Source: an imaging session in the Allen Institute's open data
# VIP cells in visual cortex follow running late, unevenly, and sometimes in reverse

VIP interneurons are known as the cells that tell visual cortex the animal is running. In this mouse, that description fitted mainly the deeper ones, and even they took seconds to reach full activity. The cells nearest the surface gained little from running, and a few were suppressed. In front of a blank screen, the VIP cells of primary visual cortex burst after a run ended. When an expected picture failed to appear, almost every cell answered if the mouse was still, but only a quarter clearly did so if it was running. Movement changed which VIP cells were active as well as how active they were.

## The circuit and the experiment

VIP cells are inhibitory neurons named for a peptide they make, vasoactive intestinal peptide. They inhibit somatostatin interneurons, which in turn inhibit pyramidal cells, so VIP activity can release the cortex's excitatory neurons. Somatostatin cells also inhibit VIP cells in return. Other work shows that locomotion activates VIP cells (Pakan et al., 2016, PMC5030095) and that high-contrast stimuli suppress them, while weak stimuli can drive them (Millman et al., 2020, PMC7591255).

Here 147 VIP cells were imaged together for 75 minutes in one seven-month-old male mouse, head-fixed on a wheel, using the calcium indicator GCaMP6f. Of these, 73 lay in primary visual cortex (V1) and 74 in the neighbouring lateral area (LM), with one field of view per area and depth. The 64 "shallow" cells were at a nominal depth of 75 µm, around the border of layers 1 and 2. The 83 "deep" cells were at 150 to 300 µm, mostly in layer 2/3.

The mouse had been trained to report changes in a stream of eight natural pictures and had seen them in 36 earlier sessions. On this day it only watched, without reward. For an hour, a picture flashed for a quarter of a second every 0.75 s. Its identity changed 360 times, and 194 flashes were left out. Five minutes of grey screen came before and after, and a 30-second film, shown ten times, closed the session. The mouse ran for a quarter of the picture hour, typically in bouts of about seven seconds.

Activity is given as percent fluorescence above each cell's quiet baseline, and differences as percentage points. "Inferred firing" is an estimate that discounts the slow decay of the indicator. All measurements below come from this one session. No synapse or other cell type was observed, so the mechanisms are interpretations.

## Running recruits the deep cells

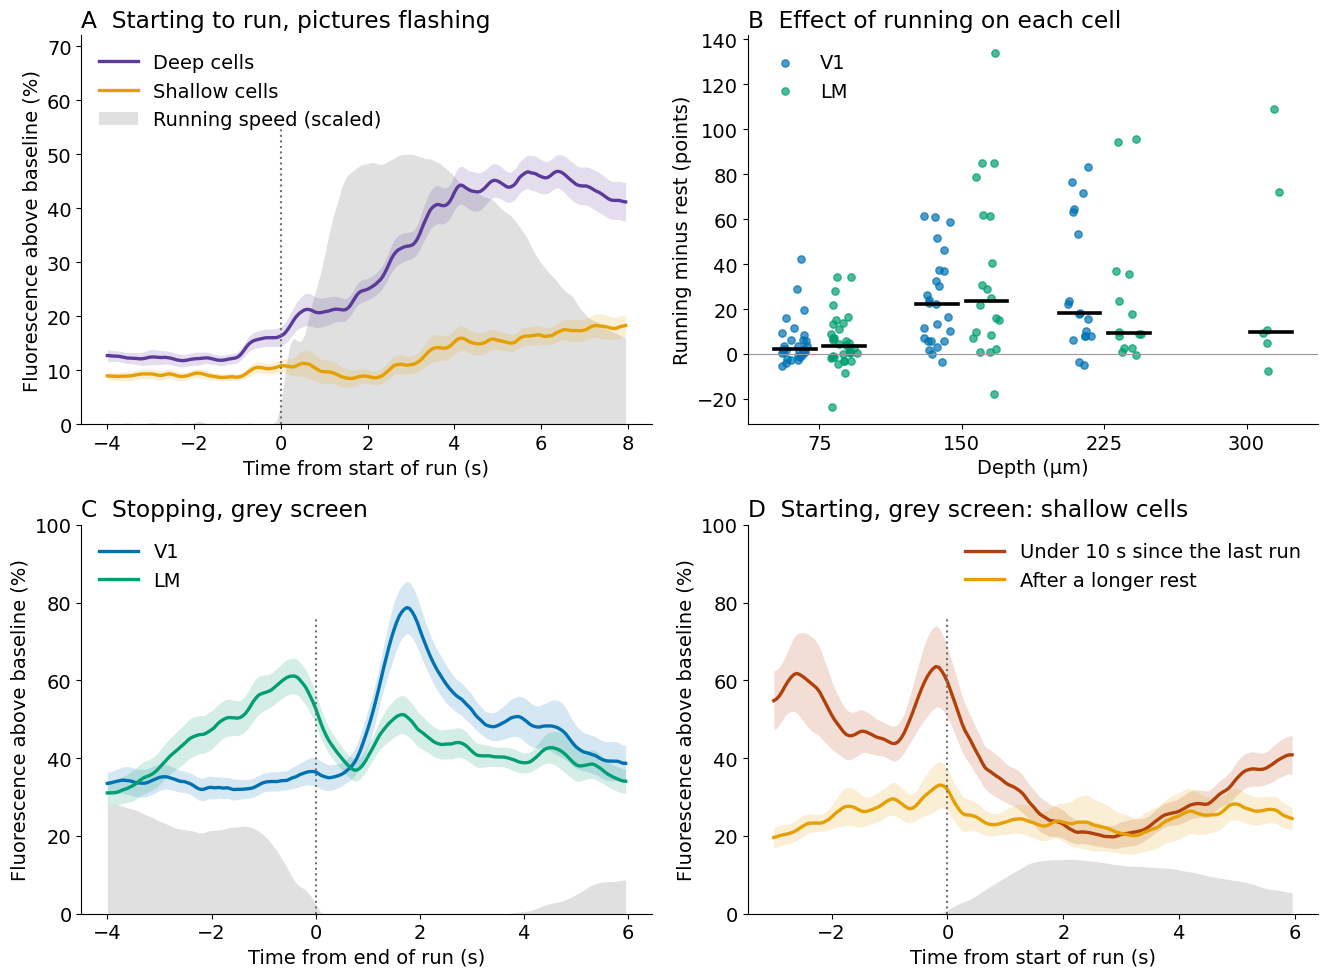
*Activity around the starts and ends of runs. Grey shapes show running speed, coloured bands are standard errors across runs, and black bars in B are medians.*

While pictures were flashing, running excited 101 cells and suppressed 12. Depth sorted them. Among deep cells, 70 of 83 were excited, and the median cell gained 17 points. Among shallow cells, 31 of 64 were excited, and the median gain was only 2.5 points. Nine of the twelve suppressed cells were shallow. The step between 75 and 150 µm appeared in both areas, from 2 to 22 points in V1 and from 4 to 23 in LM.

Shallow cells were not simply harder to see, since their responses to missing pictures were as large as those of deep cells. They were not indifferent to running either. Their sparse inferred firing rose 2.6-fold, against sixfold in deep cells.

Arousal, as measured by the pupil, did not account for the deep cells' gain. At matched pupil size they averaged 14% at rest and 42% during running. The gap was about the same at matched eye position or matched sideways displacement of the brain; vertical displacement was not measured.

A difference in cell type is one plausible cause. Bugeon et al. (2022, PMC9279161) found that most molecular types of VIP cell in V1 are more active during running, but that a putative layer 1 type does the opposite. A shallow population that mixed the two would look much like this one.

## The running signal takes seconds to build

Across 77 clean starts, the mouse reached half its peak speed in under a second. Deep cells rose a little at once, but needed 2.5 s to reach half their peak (95% interval about 2.2 to 3.2 s) and levelled off after about four. V1 came first, at about 1.9 s, and LM followed at 3.1 s. Of the 46 cells most strongly driven by running, only a handful were halfway there within a second.

The indicator does not explain this delay. At matched speeds, inferred firing was about three times higher four to eight seconds into a run than in the first two seconds. The signal also ended quickly: inferred firing began to fall as the mouse slowed and was down by two thirds in the first second after a stop. Deep cells therefore reported something closer to sustained running than to speed.

Acetylcholine is the usual candidate for the running signal. Cholinergic axons in visual cortex begin to respond about half a second after a run starts and signal running in a nearly on-or-off manner (Yogesh and Keller, 2024, PMC11281783). The slow climb here suggests an extra step. One guess is that VIP cells must gradually win their contest with somatostatin cells, each small gain removing some of the inhibition that holds them back.

## On a grey screen, stopping excites V1

The familiar pictures held most of the population down. Once the mouse had been still for ten seconds, the cells averaged 11% during the picture stream and 22% in front of plain grey. Grey was the more active condition for 113 of the 147 cells, and inferred firing was a little over twice as high. Running on grey lifted deep cells from 24% to 49% and shallow cells from 19% to 29%, in line with earlier work (Dipoppa et al., 2018, PMC5946730).

The surprise came when a run ended. V1 cells held steady for almost a second after the wheel stopped, then burst from about 35% to 80%, peaking at 1.7 s. They rose after 22 of 23 stops, and 51 of the 73 cells took part reliably, shallow and deep alike. LM was divided: its shallow cells tended to rise while its deep cells fell, leaving no net gain. The burst occurred in both grey periods and took about eight seconds to fade. It came well after the jolt of stopping and the eye movement that went with it. While pictures were flashing, stops instead lowered V1 activity by about 6 points.

When a new run began within ten seconds of the last, shallow cells were still elevated, and they fell from 52% to 24% (12 starts). After a longer rest they barely changed, from 25% to 23% (11 starts). Most of the fall at the start of a run was therefore the end of the previous burst. Only the shallow cells of LM still dipped after a long rest, from 30% to 18%, with inferred firing falling on 9 of the 11 starts.

One guess is that running delivers both excitation and inhibition to VIP cells, and that the inhibition lifts first, producing a rebound. Whisking or a change of posture after each stop could also drive the burst, and neither was measured.

## Rest and running select different cells to signal a missing picture

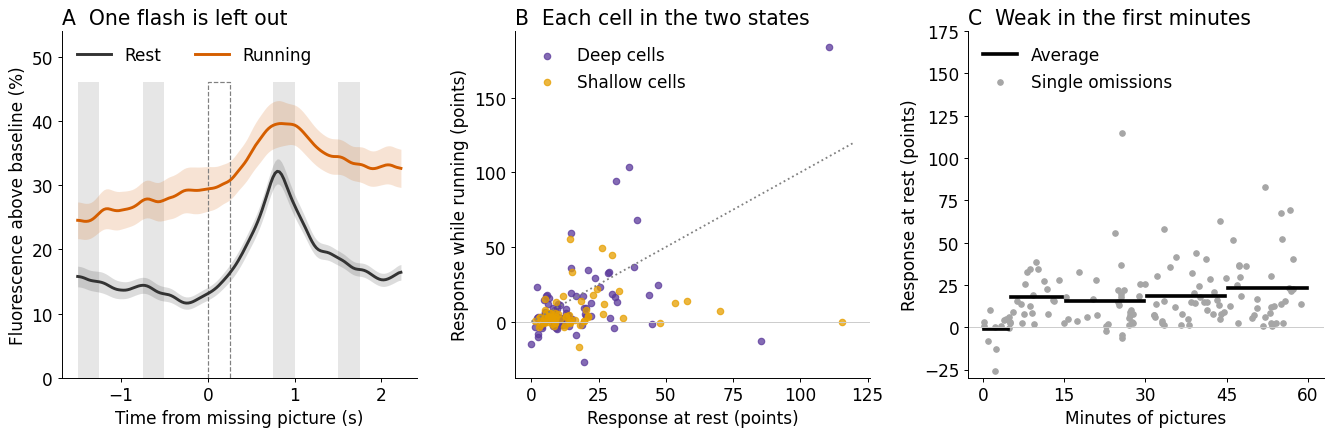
*In A, grey bars mark pictures, the dashed box marks the missing one, and bands are standard errors across omissions. In B, cells on the dotted line would respond equally in both states. C shows the population's response to each resting omission.*

VIP cells are known to ramp up when a familiar picture is omitted (Garrett et al., 2020, PMC7043888). They did so here with no task to perform. At rest, activity climbed by 17 points and peaked 0.8 s after the picture was due, just as the next one arrived. The response was reliable in 142 of 147 cells, and in 135 even with all surrounding background fluorescence subtracted.

During running, only 35 cells responded reliably. There were fewer omissions in that state, 42 against 139, and the background was noisier, but responses of resting size would still have shown in about 100 cells. The fall in the population average, from 17 to 10 points, was statistically borderline. The fall was clear in shallow cells, from 17 to 7 points.

The strongest evidence lies in the pattern of large and small responses across cells. That pattern repeated well between separate sets of omissions within a state, with correlations of 0.89 at rest and 0.81 during running. Between states the correlation was only 0.43. Arousal contributed, since the resting pattern resembled the running one more with a wide pupil (0.64) than with a narrow one (0.24).

The strongest responder at rest, a shallow LM cell, averaged 115 points. It exceeded 100 points on 35 of 139 resting omissions and on none of the 42 running ones. A V1 cell at 150 µm behaved almost identically, with 30 such responses at rest and none while running. Both responded most when the pupil was small. A deep LM cell did the reverse. It was the most running-driven cell of all, firing about 15 times more on the move, and its omission response rose from about 35 to 100 points. Another deep LM cell exceeded 100 points on average in both states.

The response need not be a signal of surprise. The cells that ramped most in the ordinary gaps between flashes also responded most to omissions (rank correlation 0.56), and electrical recordings in this task show ramps that simply continue through an omission (Nitzan and Buzsáki, 2025, PMC12094227). Recovery from picture-driven inhibition would explain this, but a rebound or added excitation is also needed: the resting peak of 31% overshot the 22% that the cells kept on steady grey. On this view, the animal's state determines which cells are near enough to threshold to fire when the inhibition lifts.

## The omission response takes minutes to appear, then lasts

The mouse knew these pictures well, yet the 13 resting omissions of the first five minutes drew almost no response, averaging −1 point. Over the next ten minutes the average was 18 points. Some early omissions fell on the fading tail of earlier activity, but inferred firing during the gap was also only a quarter of its later level. Later omissions at similar pupil sizes, and as soon after a run, gave 15 points. The early weakness appeared in both areas and at both depths.

An hour of unrewarded repetition did not wear the response down. It averaged 16, 18 and 23 points in the remaining quarters of the hour. Single omissions varied widely, however, and growth after the first five minutes was not reliable (rank correlation with time 0.12, p = 0.19).

One guess is that minutes of suppression make VIP cells more excitable, so that they rebound harder when released. An expectation of the rhythm that has to be rebuilt each day could do the same, and a single session offers only one beginning to judge from.

## Most V1 cells share one favourite picture

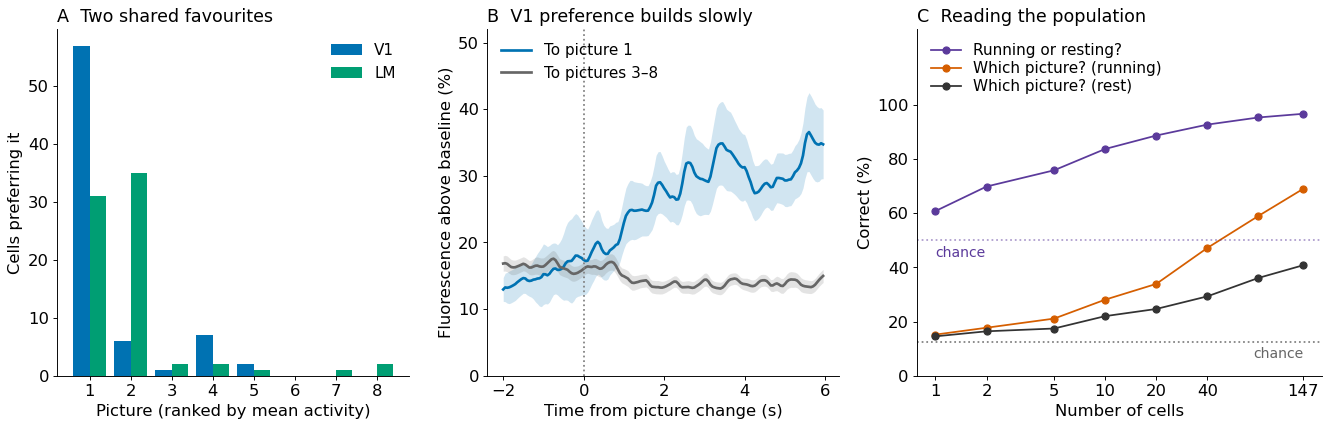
*A, the picture during which each cell was most active. B, average V1 activity after a change of picture. C, accuracy on held-out stretches of the session, using randomly chosen cells.*

The cells did not divide the eight pictures among themselves. In V1, 57 of 73 were most active during the same one. Because these cells fluctuate together, some agreement is expected by chance, but shuffled picture labels typically gave only 29 (p = 0.009). The favourite held in both halves of the hour and in both states. In LM, 31 cells preferred that picture and 35 a second one, leaving eight cells for the other six pictures.

The V1 preference grew with repetition. Activity averaged 19% on the favourite's first flash and 30% on its third to fifth. Inferred firing roughly doubled, and it did so even when the mouse stayed still. In LM such a build-up of firing was not reliable. A change of picture in itself added little in either area, about 5 points at most.

After ten seconds of rest, the favourite left V1 cells at 16%, near their 19% on grey, while the other pictures held them at 8 to 10%. During running it excited them. They averaged 49%, against 37% when running on grey, and their inferred firing peaked about 0.3 s after each flash began. The favourite may offer only weak contrast in the part of the scene that this patch of cortex sees. VIP cells that pool input from the same neighbours would inherit the same preference. This remains a guess, since the pictures were not available for inspection.

## Ten cells report running, but naming the picture takes many

One randomly chosen cell distinguished running from rest with 61% accuracy over a single flash cycle, where chance is 50%. Ten cells reached 84%, forty reached 93% and the whole population 97%.

Picture identity was spread more thinly. Against a chance level of 12.5%, ten cells named the picture on 28% of flashes during running, forty on 47% and all 147 on 69%. The small differences beneath the shared favourites thus add up to substantial information. Speed, pupil, eye position and brain movement together gave only 22%.

At rest, with equal numbers of flashes, the population reached 41%. Arousal contributed here, since resting accuracy was 50% with a wide pupil and 39% with a narrow one. During running, sixty deep cells outperformed sixty shallow ones, 62% to 39%, while V1 and LM differed less, each near 50%.

This code was slow. Accuracy during running was 28% on the first flash of a new picture and close to 80% from the sixth onwards. Lingering calcium explains some of that, and inferred firing alone gave 45% during running and 22% at rest. Running probably lifts deep cells far enough above threshold for small differences in visual input to show in their firing. They then describe the last few seconds of the scene better than its latest change.

## One moment of a film ignites most of the V1 population

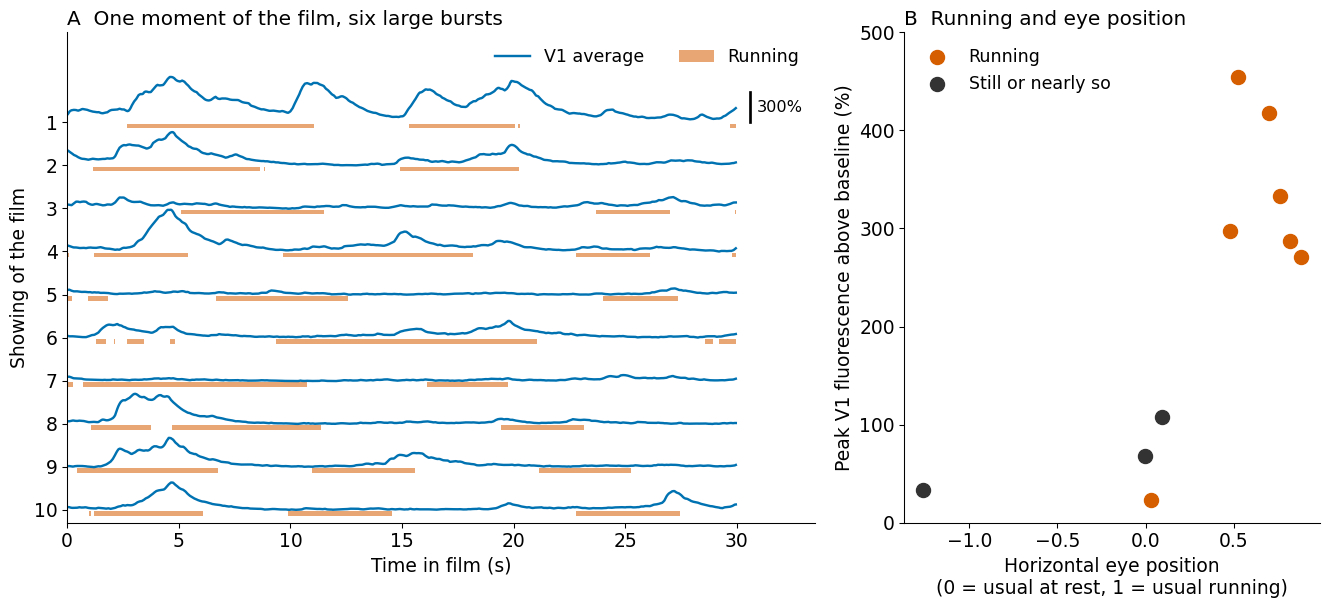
*A, average V1 activity on each showing, with running marked underneath. B, the peak between 3 and 6 s on each showing.*

The film took up 7% of the session, yet 81 of the 147 cells reached their highest activity during it, two thirds of them on the first showing. On six of ten showings, average V1 activity surged to between 270% and 450%, roughly ten times the level reached during an omission. Five of these bursts peaked within 0.2 s of one another, about 4.6 s into the film. In each burst, most V1 cells exceeded a level they reached for only 1% of the picture hour. LM followed more weakly. On the other four showings, the V1 peak was just 24 to 107%. Three later moments also drove V1 above 300%, but only on the first showing.

The mouse was running as all six bursts developed, and was still or nearly still on three of the four failures. Running in the rest of the film typically gave only 25%, so the burst seems to need both the scene and the state. One showing breaks this rule: the mouse ran fast and nothing happened. On that occasion its eye stayed near the resting position, whereas in all six bursts it had shifted sideways, as it usually did during running.

VIP cells in V1 are known to respond strongly to faint front-to-back motion (Millman et al., 2020), and this moment of the film may contain something similar. Running could open the gate by exciting the cells, by moving the right part of the scene onto their receptive fields, or both. Ten showings cannot separate these possibilities, and scene and running together predicted only about a fifth of the variation in V1 activity on held-out showings.

## What this suggests about the circuit

In this mouse, VIP cells did not act as a single switch thrown by locomotion. Familiar pictures held most of them down. Sustained running slowly lifted the deep cells and made them more informative about the scene. Shallow cells signalled a missing picture best in stillness, and on a blank screen V1 cells at both depths burst after a run was over. If all of these cells inhibit somatostatin cells, disinhibition depends on the scene and on the last several seconds of behaviour as well as on running itself. Testing that idea will take more animals, and recordings from the cells that these neurons inhibit.

